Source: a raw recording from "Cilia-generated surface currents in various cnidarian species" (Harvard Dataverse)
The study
The authors filmed live cnidarians of many groups (corals, anemones, corallimorpharians, zoanthids, octocorals, hydrozoans and medusa-forming groups) after applying fluorescent beads, to trace any water movement along the body surface. There are usually three specimens or colonies per species; no treatments or controls are recorded.

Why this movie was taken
It is one recording of this survey, listed as Ricordea sp. specimen #3 (specimen numbers disagree between the authors' files). Ricordea is a corallimorpharian, a flat polyp whose oral disc bears short berry-like tentacles. A concentrated suspension of 63-75 µm beads was applied at an unrecorded time. Colour video under red fluorescence lighting: beads are bright dots or clumps, or discs when out of focus. Cilia are not labelled and no tissue stain is recorded. Orientation is unknown; the animal may fill only part of the view. Single view, roughly 13 µm/pixel (inferred), 300 frames 0.1668 s apart, covering 0.0-49.9 s of a 72 s video; one frame in five kept, margins cropped. Beads can also move by sinking, leftover flow or the animal's own movements, and can stick in mucus; whole-view shifts can come from the camera.

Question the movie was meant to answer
Do beads move along the surface of this polyp, and if so where, in which direction and how fast, and does the animal itself move?

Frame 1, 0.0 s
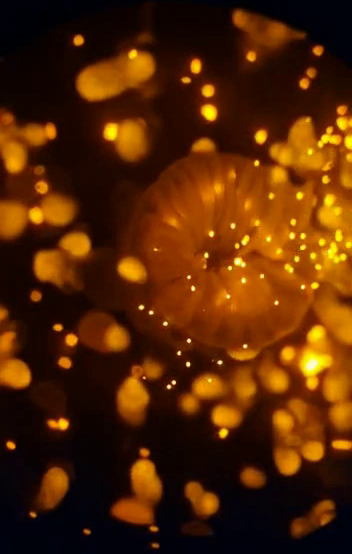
The system is probably the oral face of a Ricordea polyp, centred on its raised mouth cone. The cone's wall is thrown into radial ribs and furrows converging on a dark central slit, most likely the mouth. In corallimorpharians the mouth opens into a pharynx, and internal mesenteries partition the gut cavity, a plan the ribs may reflect. Around the cone, many rounded bodies of several bead widths fit the short, berry-like tentacles; their glow without a stain is probably the animal's own fluorescence, though smaller soft discs could be out-of-focus beads.

In other anthozoans, epidermal cilia drive water and mucus across the oral surface, carrying food toward the mouth or sediment away, while muscles and gut-fluid pressure reshape the cone and tentacles. The beads will test whether such transport operates here, though sinking, residual flow or body movement could also shift them.

At the start, the mouth gapes slightly as a dark opening about 0.3 mm across, four or five bead widths and so wide enough to admit beads. Beads are sharply focused on the ribs, several lie around the mouth, and others form a loose scatter along the cone's lower margin. They are densest on one flank and the neighbouring tentacles, probably reflecting where the suspension landed. A single frame cannot show whether beads near the mouth were carried there, settled, or are held in mucus.

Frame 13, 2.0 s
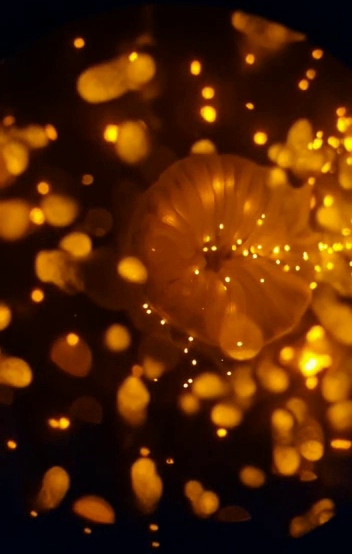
The polyp's oral surface is already moving beads toward the mouth and away from it at the same time, most plausibly by epidermal cilia. On one flank beads stream over the ribs to the end of the slit; one travels about 0.9 mm in 1.8 s, or 0.5 mm/s, peaking near 0.7 mm/s. Beads on the opposite side also move inward: one climbs from the lower ribs at about 0.4 mm/s and another, just outside the cone, crosses its edge. Several beads beside the row at the slit's end instead leave the mouth at 0.2-0.25 mm/s, so inflow and outflow meet there. Sinking down a slope or uniform leftover flow would not easily give opposite directions side by side. The cone and tentacles hold their shape, so muscle contraction is not dragging the beads. The row may mark a mucus strand or a furrow that channels flow; no bead is seen being swallowed.

Beads scattered along the far margin creep more slowly toward the cone. Several large, soft discs drift on mixed paths, including one outward across the cone, so they are probably out-of-focus beads in overlying water rather than tentacles, narrowing my earlier identification.

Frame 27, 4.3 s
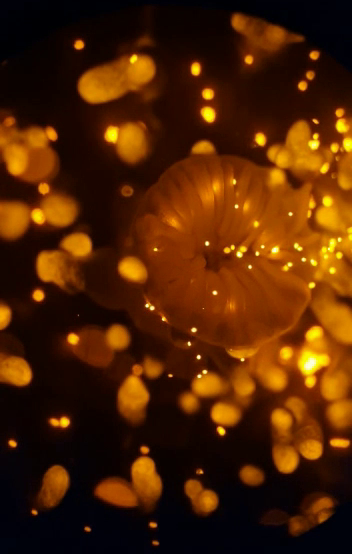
The polyp's oral surface carries beads up to the mouth and then round it, not only into its centre. On the lower flank a bead climbs the ribs about 0.75 mm in 2.3 s, quickening from 0.2 to nearly 0.5 mm/s. An earlier climber reaches the slit's edge, rounds its far end and emerges on the other side at about 0.25 mm/s instead of being swallowed, and two more cross the slit toward the row at 0.12 mm/s. Beyond the mouth, two beads travel outward at about 0.2 mm/s and slow below 0.1 mm/s. In black corals, which are also hexacorals, ciliary flow likewise rises to the mouth, spreads toward the tentacles and forms vortices [PMC13319206].

One furrow seems to hold its own small eddy: a bead on the far ribs surfaces, slides about 0.1 mm toward the mouth, sinks from sight and resurfaces on the same rib 3.3 s later.

Out-of-focus discs and several free beads drift toward the row's flank, so a background current may help the outward beads. It explains the climber less well, since that one moves obliquely against it. Beads below the cone creep inward at about 0.1 mm/s. The whole view shrinks evenly by just under 1%, which looks like refocusing rather than muscular pull.

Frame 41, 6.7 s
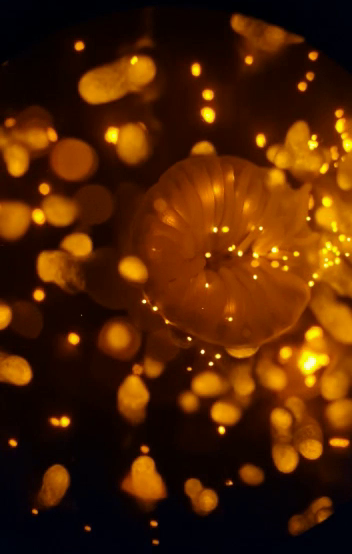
The polyp is still lifting beads from the cone's lower margin toward the mouth, most likely by epidermal cilia beating upslope. One bead creeps at the rim, reaches about 0.6 mm/s as it mounts the ribs, then slows to about 0.1 mm/s. A second, ahead of it, slows from about 0.4 to 0.1 mm/s as it reaches the slit's edge, and a third climbs in the second half at up to 0.5 mm/s. The slowing could mean weaker or opposing ciliary flow near the lips, or mucus drag.

The mouth also gives a bead back. At 5.8 s a dim bead shows inside the opening; by 6.0 s it is sharp at the far lip and moves to the row at 0.25 mm/s. No visible bead had just gone in, so it came from within the slit or from under a fold.

An earlier arrival drifts off the lips over the far ribs at 0.13 mm/s, yet a bead on that flank moves inward to meet it at about 0.3 mm/s, which weakens simple one-way clearance.

The dim discs now drift almost in parallel at about 0.2 mm/s. This overlying current runs across the climbing beads' path, so it cannot explain the climb. The cone keeps its shape.

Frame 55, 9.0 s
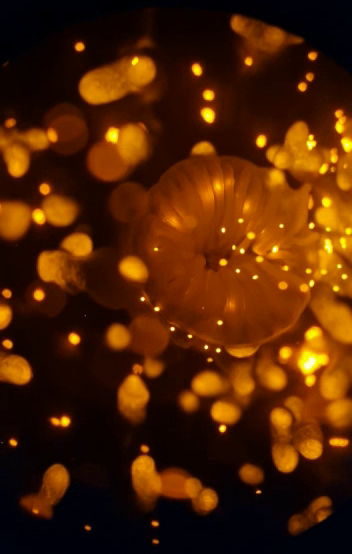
The polyp now hides and releases beads through folds around the lips. The bead waiting below the slit does not cross it: between about 6.9 and 7.7 s it dims in place to a thin streak, as if slipping into a furrow. A half-hidden bead shows at the slit's edge at 7.5 s, and by 7.8 s one is leaving over the far ribs at 0.3-0.4 mm/s. The far-flank bead that had been approaching slips partly behind a fold, which lights up around it, then resurfaces by the slit at 8.2-8.3 s and departs the same way at about 0.4 mm/s. Another bead comes out at the lower lip at 8.3 s.

The light seen through the tissue shows that beads travel under translucent folds, so disappearing at the mouth need not mean being swallowed. Ciliary flow off the lips, perhaps with a small eddy over the opening, would explain the exits, which exceed the overlying drift of about 0.2 mm/s. Neighbouring beads moving outward at 0.1-0.2 mm/s could simply ride that drift.

A climber crosses the lower ribs, briefly at 0.6 mm/s, and dims behind the lower lip at 8.5 s; another leaves the rim at about 0.2 mm/s. The supply from the margin continues while the cone holds its shape.

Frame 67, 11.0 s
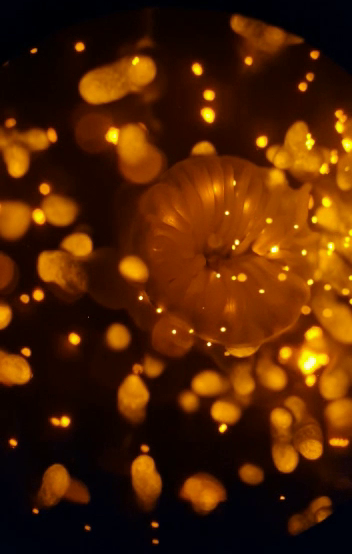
The polyp keeps feeding beads up one route from the cone's lower margin, which points to a lasting local ciliary stream rather than chance collisions. The leading bead climbs the ribs at 0.5-0.6 mm/s during the first second and meets another bead that has turned back toward the slit at about 0.2 mm/s. At 10.2-10.7 s one of the two slips under a fold, whose tissue glows, and only one is left just below the slit. A second climber leaves the rim close to the same place and rises at only 0.14 mm/s. Neighbouring rim beads hardly advance, so lift seems strongest here, perhaps because a furrow channels the flow or because the others are held in mucus.

The lips release another bead at 9.2 s, first as a dim sliver at the slit's lower edge; it may be the climber that went behind that lip 0.7 s before. Beyond the lips, one bead turns and moves outward at about 0.2 mm/s, close to the discs' crosswise drift of 0.2 mm/s.

On the other flank a bead dims without moving away, then recovers; such repeated fading fits slow turning in a furrow. One bead in the row stays fixed, suggesting adhesion. The cone holds its shape.

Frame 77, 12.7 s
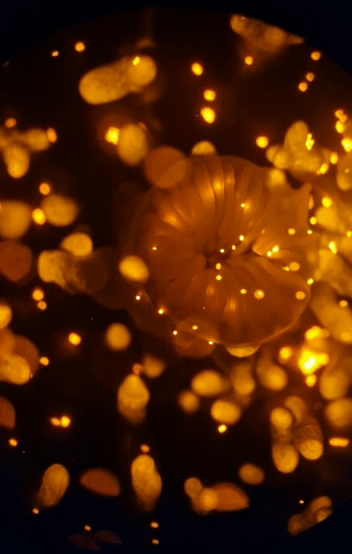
The polyp's stream from the lower margin lifts the second climber and then hides it. After its slow start this bead rises along the ribs at about 0.5 mm/s, and at 11.7 s it drops from view while a diffuse glow spreads beneath the ribs. The glow creeps about 0.2 mm toward the mouth in half a second and then stays put, so the bead has probably entered a furrow or slid under a fold and lodged there. Beads still on the rim barely creep, so transport seems to quicken once a bead leaves the margin, perhaps because it escapes mucus or slower water.

The mouth then releases two beads. The first shows as a sliver at the slit's far end at 12.3 s and is sharp on the far lip at 12.5 s; the second follows in the opening by 12.7 s, lining up with the bead still stalled below. The climber's glow persists throughout, so neither is the climber, and both probably went under the folds earlier.

Beyond the mouth, beads move outward at 0.1-0.2 mm/s, at or below the overlying drift, so their departure is weak evidence for ciliary clearance. The cone and tentacles stay still.

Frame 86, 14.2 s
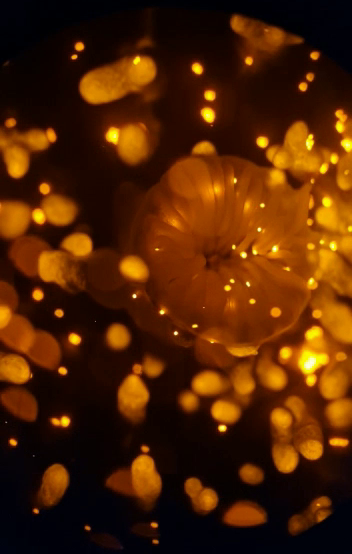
The polyp's cone now appears to lie under layered flow, with inward transport near the tissue and outward drift above it. A sharply focused bead emerges from beneath a blurred disc on the lower ribs and moves toward the mouth, slowly at first, then at about 0.3 mm/s. The disc, higher in the water, slides the opposite way at 0.18 mm/s. On the row's flank another bead also runs in to the slit, at up to 0.4 mm/s. Epidermal cilia best explain these paths, since the overlying current opposes them.

Two beads just below the slit instead retreat over the ribs at 0.12-0.17 mm/s, close to the drift's speed and direction, and one softens as it goes. They may have risen out of the ciliary layer, so reaching the lips does not guarantee entry or passage across. Beads beyond the mouth also leave at about 0.16 mm/s, which drift alone could explain.

No rim bead begins climbing, so the stream I called lasting looks intermittent. Off the cone, one of two adjacent beads drifts away while its neighbour stays put, probably stuck. The cone holds its shape.

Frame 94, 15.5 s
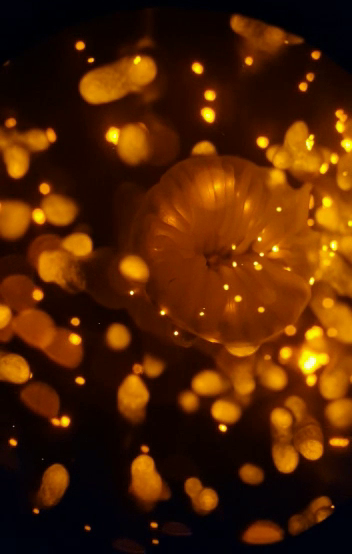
The polyp resumes lifting beads from the cone's lower margin, but only briefly. A rim bead, almost still before, climbs about 0.2 mm at up to 0.2 mm/s and then halts on the lower ribs at 15.3 s, while two nearby rim beads barely move, perhaps held by mucus or slower water. Ahead, the bead already on its way in reaches the fold below the slit at up to 0.4 mm/s. At 14.8-15.0 s it dims to a glow under the tissue, then resurfaces beside the slit at 15.2 s, so it passed through a fold rather than into the gut.

At the lips, beads gather beside the slit and then spread away over the adjacent ribs at about 0.3 mm/s. This fits turning or recirculating flow better than swallowing. Farther out, one bead reverses toward the lips at 0.1-0.2 mm/s while its neighbour moves outward at 0.16 mm/s, so that flank does not have one uniform clearance stream.

Free beads off the cone drift at about 0.2 mm/s, so the current can explain many departures, including retreats below the slit, but not the climb or reversal. The cone holds its shape.

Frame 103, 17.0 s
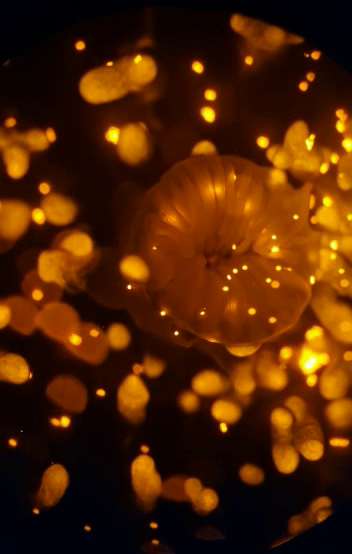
The polyp now gives a clear sign that beads can leave the mouth. Two beads show at the slit's far end as dim, half-hidden shapes at 15.7-15.8 s and are sharp by 16.0 s, while the visible neighbours beside and below stay in place. The newcomers then move out over the adjacent ribs, one at about 0.6 mm/s before slowing to 0.3 mm/s, the other at 0.23 mm/s. The first one's initial speed is well above the overlying drift of about 0.2 mm/s, so drift alone does not explain that exit. Outward-beating cilia on the lips or flow from the pharynx could drive it. Beads had earlier slipped into furrows and under the lips, so these may be the same ones resurfacing. In black corals, particles are occasionally seen ejected from the mouth [PMC13319206].

A third bead beside the slit turns back toward it at up to 0.3 mm/s, so a local eddy is likely.

Farther out, beads leave at 0.16-0.18 mm/s, close to drift. The rim climber stays where it halted, perhaps caught in mucus, so supply from the margin is paused. Two beads by the slit also hardly move, and the cone shows no contraction that could squeeze beads out.

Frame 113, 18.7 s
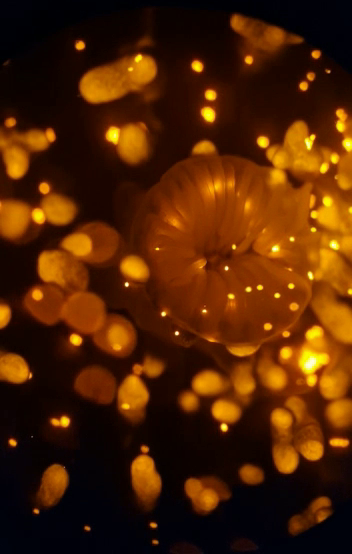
The polyp's lips now take a bead in while the supply from the lower margin has paused. One bead beside the slit heads into it at 0.4 mm/s for the first half second, then runs along the opening at about 0.2-0.25 mm/s to its opposite end. At 18.4-18.7 s it slides beneath the lip there: the lip tissue lights up and the bead itself is gone. Free beads and those leaving the cone drift nearly the opposite way, so ciliary flow, or water drawn toward the pharynx, probably moves it. Whether it enters the pharynx or only passes under the lip cannot be seen.

Beneath the incoming bead a second one shows dimly in the slit at 17.7 s, is sharp by 17.9 s, then edges outward at only about 0.1 mm/s. This repeats the earlier emergence from the mouth or a hiding fold.

The pair that emerged earlier now retreats at 0.18-0.19 mm/s, matching free beads off the cone, so drift may have taken over from any lip-driven exit. The blurred discs move at similar speed but at an angle to these beads, suggesting currents vary with depth. Rim beads barely creep, and the cone shows no contraction.

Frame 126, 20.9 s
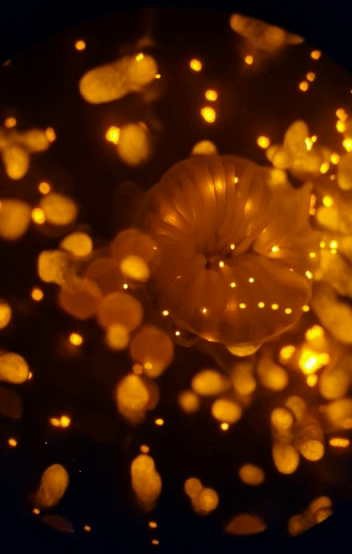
The polyp's mouth region again releases beads instead of retaining them. The bead already at the slit creeps outward at 0.11 mm/s. A second shows as a sliver at the lower lip at 18.9 s and leaves at 0.4 mm/s before slowing to about 0.2 mm/s. It may be the bead that had just slid under the lip, since the two points lie only about 0.2 mm apart and 0.3 s would suffice at speeds seen here. A third shows as a sliver at 20.4 s and is sharp by 20.7 s. Repeated emergence supports outflow from the pharynx or outward-beating lip cilia, with folds hiding the beads on the way.

Earlier departures line up in a row of five across the adjacent ribs, retreating at 0.09-0.16 mm/s. They move slower than the overlying discs (about 0.2 mm/s) and on a steeper outward path, so drift alone fits less well than I suggested; cilia or the surface's slope may deflect them.

On the far ribs, the bead cycling in its furrow resurfaces about 3.2 s after its last turn, so that small eddy is persistent. Lower-rim beads hardly move, so supply there remains paused, and the cone holds its shape.

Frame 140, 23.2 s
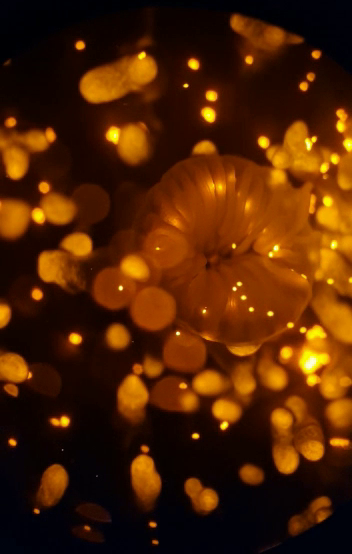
The polyp's ciliary stream from the lower margin has restarted, and it draws a bead into a furrow rather than visibly into the mouth. A rim bead that had hardly moved crosses the ribs at about 0.5 mm/s. From 22.2 s it sinks between two ribs, which light up on either side of it; by 22.9 s it is a faint spark and then gone, about 0.3 mm short of the slit. The furrow may lead it on under the lips, but ingestion is not shown. Its immediate rim neighbour stays put, probably stuck.

On the flank at the slit's other end, one of the beads that had drifted out there travels back inward against the drift, peaking near 0.55 mm/s before slowing beside a fixed bead. Inward transport thus comes from two sides at once.

Beads that left the lips keep retreating, at 0.05-0.1 mm/s near the mouth and 0.14 mm/s farther out, below the overlying drift of nearly 0.2 mm/s. One turns sideways and crosses between them at up to about 0.35 mm/s, which supports a local eddy. The cone keeps its shape.

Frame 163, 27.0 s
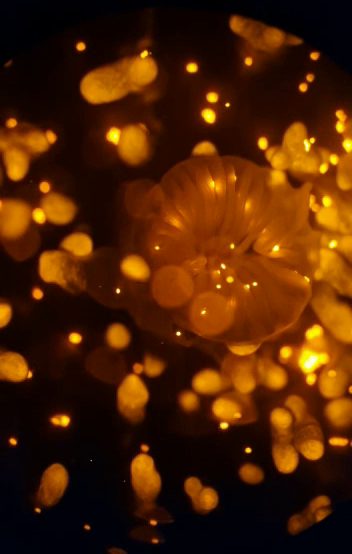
The polyp is drawing beads back toward its mouth, so the outward row was not a committed clearance stream. The bead nearest the mouth's side turns first, and from about 25 s others stop retreating and move inward across the ribs, averaging 0.25-0.4 mm/s and peaking at 0.4-0.7 mm/s. One of them had left the slit at 12.7 s, so it has closed a loop in about 13 s. They now travel against the overlying drift of nearly 0.2 mm/s, so epidermal cilia or water pulled toward the lips best explain the return. At 26.5-27.0 s one slides under the lip at the slit's far end, which lights up, and about the same moment another bead comes out of the slit.

The bead that had slowed beside a fixed neighbour runs along the opening at about 0.5 mm/s, then swings out over the lower ribs at roughly 0.15 mm/s. A larger, softer bead also leaves the lips at 0.13 mm/s as others approach. Side-by-side opposite motion strengthens the case for recirculation over simple convergence or expulsion.

Crossings and passing discs obscure some identities near the slit. The stuck rim bead is still in place, and the cone shows no contraction.

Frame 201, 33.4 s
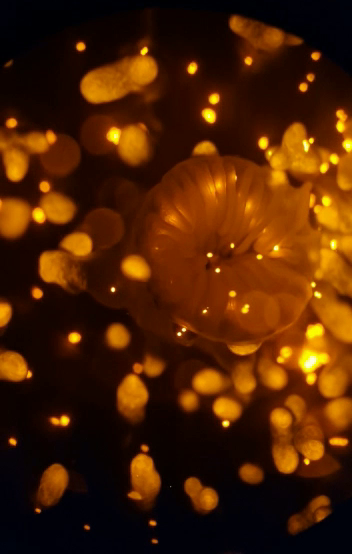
The polyp's mouth region has switched back to net outward release, so the inward surge was only one phase of a recirculating flow. By 29.2 s the last returning bead reaches the slit, and another has sunk into a furrow on the lower ribs. Over the next seconds one bead at the slit's corner slips out of sight and back about four times, as if turning in a small eddy there. Further beads appear at the slit at 30.9 and 31.7 s.

The larger bead travels about 1.2 mm at a steady 0.2 mm/s, passes the cone's rim without slowing and reaches the bead-laden tentacles. Its speed matches the overlying discs, though its path is steeper, so it probably rides drift above the ciliary layer. A smaller follower slows from about 0.12 to 0.06 mm/s, perhaps closer to mucus or opposing cilia, and another catches up with it at 0.16 mm/s. A bead on the same ribs hardly moves, indicating adhesion.

Near the lips, one of the newly emerged beads turns inward at 0.15 mm/s while the other leaves at about 0.25 mm/s. A second bead creeps along the lower rim and comes to rest beside the stuck one by about 31 s, so no climb resumes. The cone shows no contraction.

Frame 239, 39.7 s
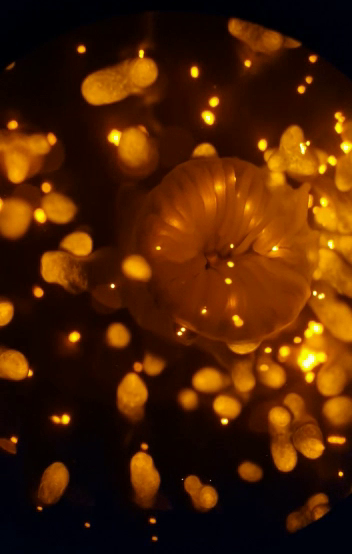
The polyp's mouth region keeps shedding beads across its lower ribs while others are drawn in, so inward and outward transport run at once. A free bead arriving from outside the cone is caught up over the far ribs and travels about 1 mm inward at 0.45 mm/s, peaking near 0.7 mm/s, well above drift and probably driven by cilia. It meets the fixed bead at the slit's end at 36.9 s and is lost in a glow beside it by 37.6 s, probably under a fold. A bead that had been leaving turns back on the lower ribs and goes under the lower lip at about 35.5-36.4 s.

Two beads come out meanwhile. One shows at the lower lip at 36.7 s, before the newcomer vanishes, so it is a different bead; it moves out at only 0.09 mm/s. The other appears at the slit at 38.7 s and leaves at 0.23 mm/s.

The bead beyond the slit's far end travels 1.2 mm at a steady 0.19 mm/s, past the rim and among the tentacles. Another leaves at 0.16 mm/s, overtaking a neighbour that slows below 0.05 mm/s just beyond the rim. Drift of 0.15-0.2 mm/s could carry much of this traffic.

The two lower-rim beads stay put. The view shrinks evenly by about 1% near the end, more like refocusing than contraction.

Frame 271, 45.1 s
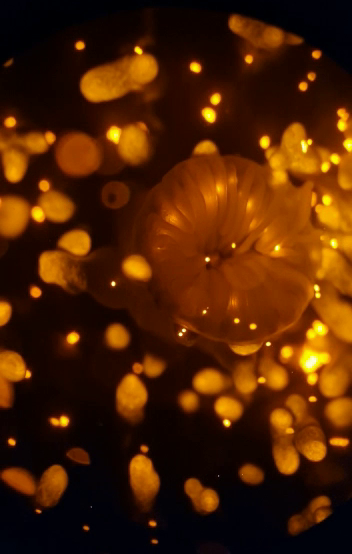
The polyp brings one of its outgoing beads back to the mouth, closing a full loop in about 12 s. This bead left the slit near 33 s, stalled on the lower ribs about 0.8 mm out, and turns at about 42 s. It then climbs 0.8 mm in 2.5 s, peaking near 0.65 mm/s, and reaches the slit's far end by 44.9 s. It looks broad and soft on the slow way out and small and sharp, like beads lying on the ribs, on the fast way back. That fits outward flow higher in the water and inward ciliary flow close to the tissue; entry into the mouth is not established. In a stony coral, vortices of this kind near the tissue vanish when cilia are arrested [PMC7200650].

Three other beads still travel outward at different speeds: about 0.16 mm/s on the ribs, 0.15 mm/s across the rim, and 0.1 mm/s for one that is overtaken and nearly stops. A fourth stays almost fixed just beyond the rim, perhaps nearer the tissue.

Overlying discs move crosswise at 0.15-0.2 mm/s. The stuck pair at the lower rim has not moved. The cone shows no contraction; the view's even 1.5% spread by 42.4 s mostly undoes the earlier shrinkage and is probably a focus change.

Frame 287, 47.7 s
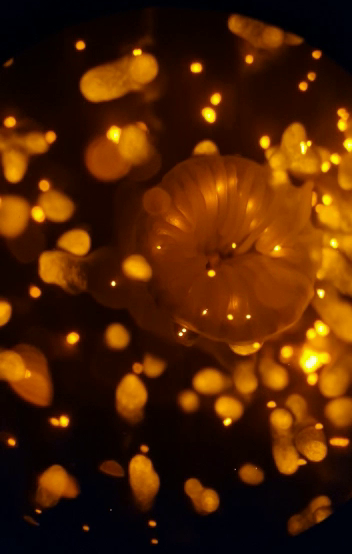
The polyp pulls another departing bead back, this one from beyond the cone's edge, so crossing the rim does not commit a bead to leaving. After sitting almost still just outside the rim, it turns and climbs the ribs, quickening from about 0.1 to 0.25 mm/s and sharpening as it comes. A neighbour nearer the mouth stalls, then also edges inward, while the bead between them keeps moving out at 0.09 mm/s and passes the returning one near the rim. Opposite motion so close together favours recirculation, with inward ciliary flow near the tissue and outward flow slightly above it.

At the lips, the bead that had just completed its loop barely moves for a second, then leaves over the lower ribs at up to 0.13 mm/s, starting a second circuit without evident capture. On the flank beyond the slit, a fixed bead that dims and brightens every 4-5 s comes back into view by 46.4 s; it probably turns slowly in a furrow.

Beads among the tentacles still travel outward at about 0.15 mm/s, consistent with drift. The overlying discs oppose the returning bead's sideways course. The cone neither contracts nor spreads.

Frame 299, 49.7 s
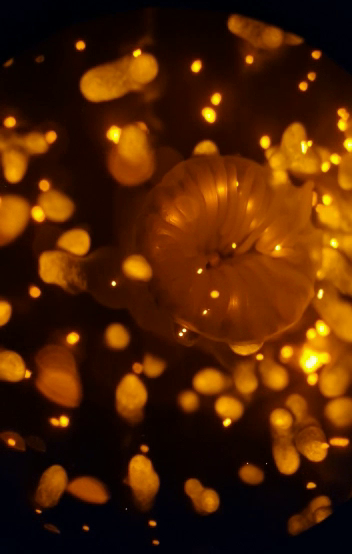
The polyp drives another looping bead from its lower ribs to the lips while releasing one beside it, so two-way transport persists to the end. Of the two beads near the lower rim, one left the slit near 37 s and now speeds up to about 0.5 mm/s. It passes very close to the bead leaving the slit at 0.14 mm/s and reaches the edge of the opening, about 12-13 s after it set out. It moves sideways against the overlying discs (0.15-0.2 mm/s), so inward ciliary flow near the tissue best explains it. The second runs inward at about 0.5 mm/s and sinks among the ribs at 48.4 s, leaving a glow beneath them, so it is in a furrow or under a fold and ingestion is unproven.

On the far ribs the bead cycling in its furrow surfaces again at 48.7 s, having kept its 3.2 s rhythm since the start, and the flank bead fades on its own slower cycle. Such regular, local turning fits steady ciliary eddies in the furrows better than a wandering residual current.

Beads among the tentacles leave at about 0.1-0.15 mm/s, as drift would carry them. The cone never contracts, so surface flow, probably ciliary and recirculating at the lips, remains the best explanation for inward transport.

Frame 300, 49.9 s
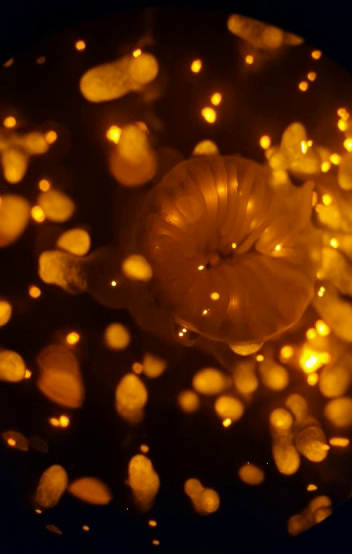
The polyp's two-way transport continues through this last sixth of a second, too short an interval to show a new phase. The bead that came up from the lower ribs shifts about 0.05 mm along the slit's edge, roughly 0.3 mm/s, so it has not been captured, though one step cannot show whether it will enter the mouth or turn away. Meanwhile the bead below the lips keeps moving outward at about 0.15 mm/s.

The blurred discs overhead advance crosswise at a similar 0.15-0.2 mm/s, while beads on the ribs beside the slit, the pair at the lower rim and several beads lying among the tentacles stay fixed. That contrast fits layered flow over beads held by mucus or tissue, and rules out a shift of the whole view. The cone and tentacles do not move, so muscle is not driving the transport; cilia remain the likely, but unseen, source of the inward flow.

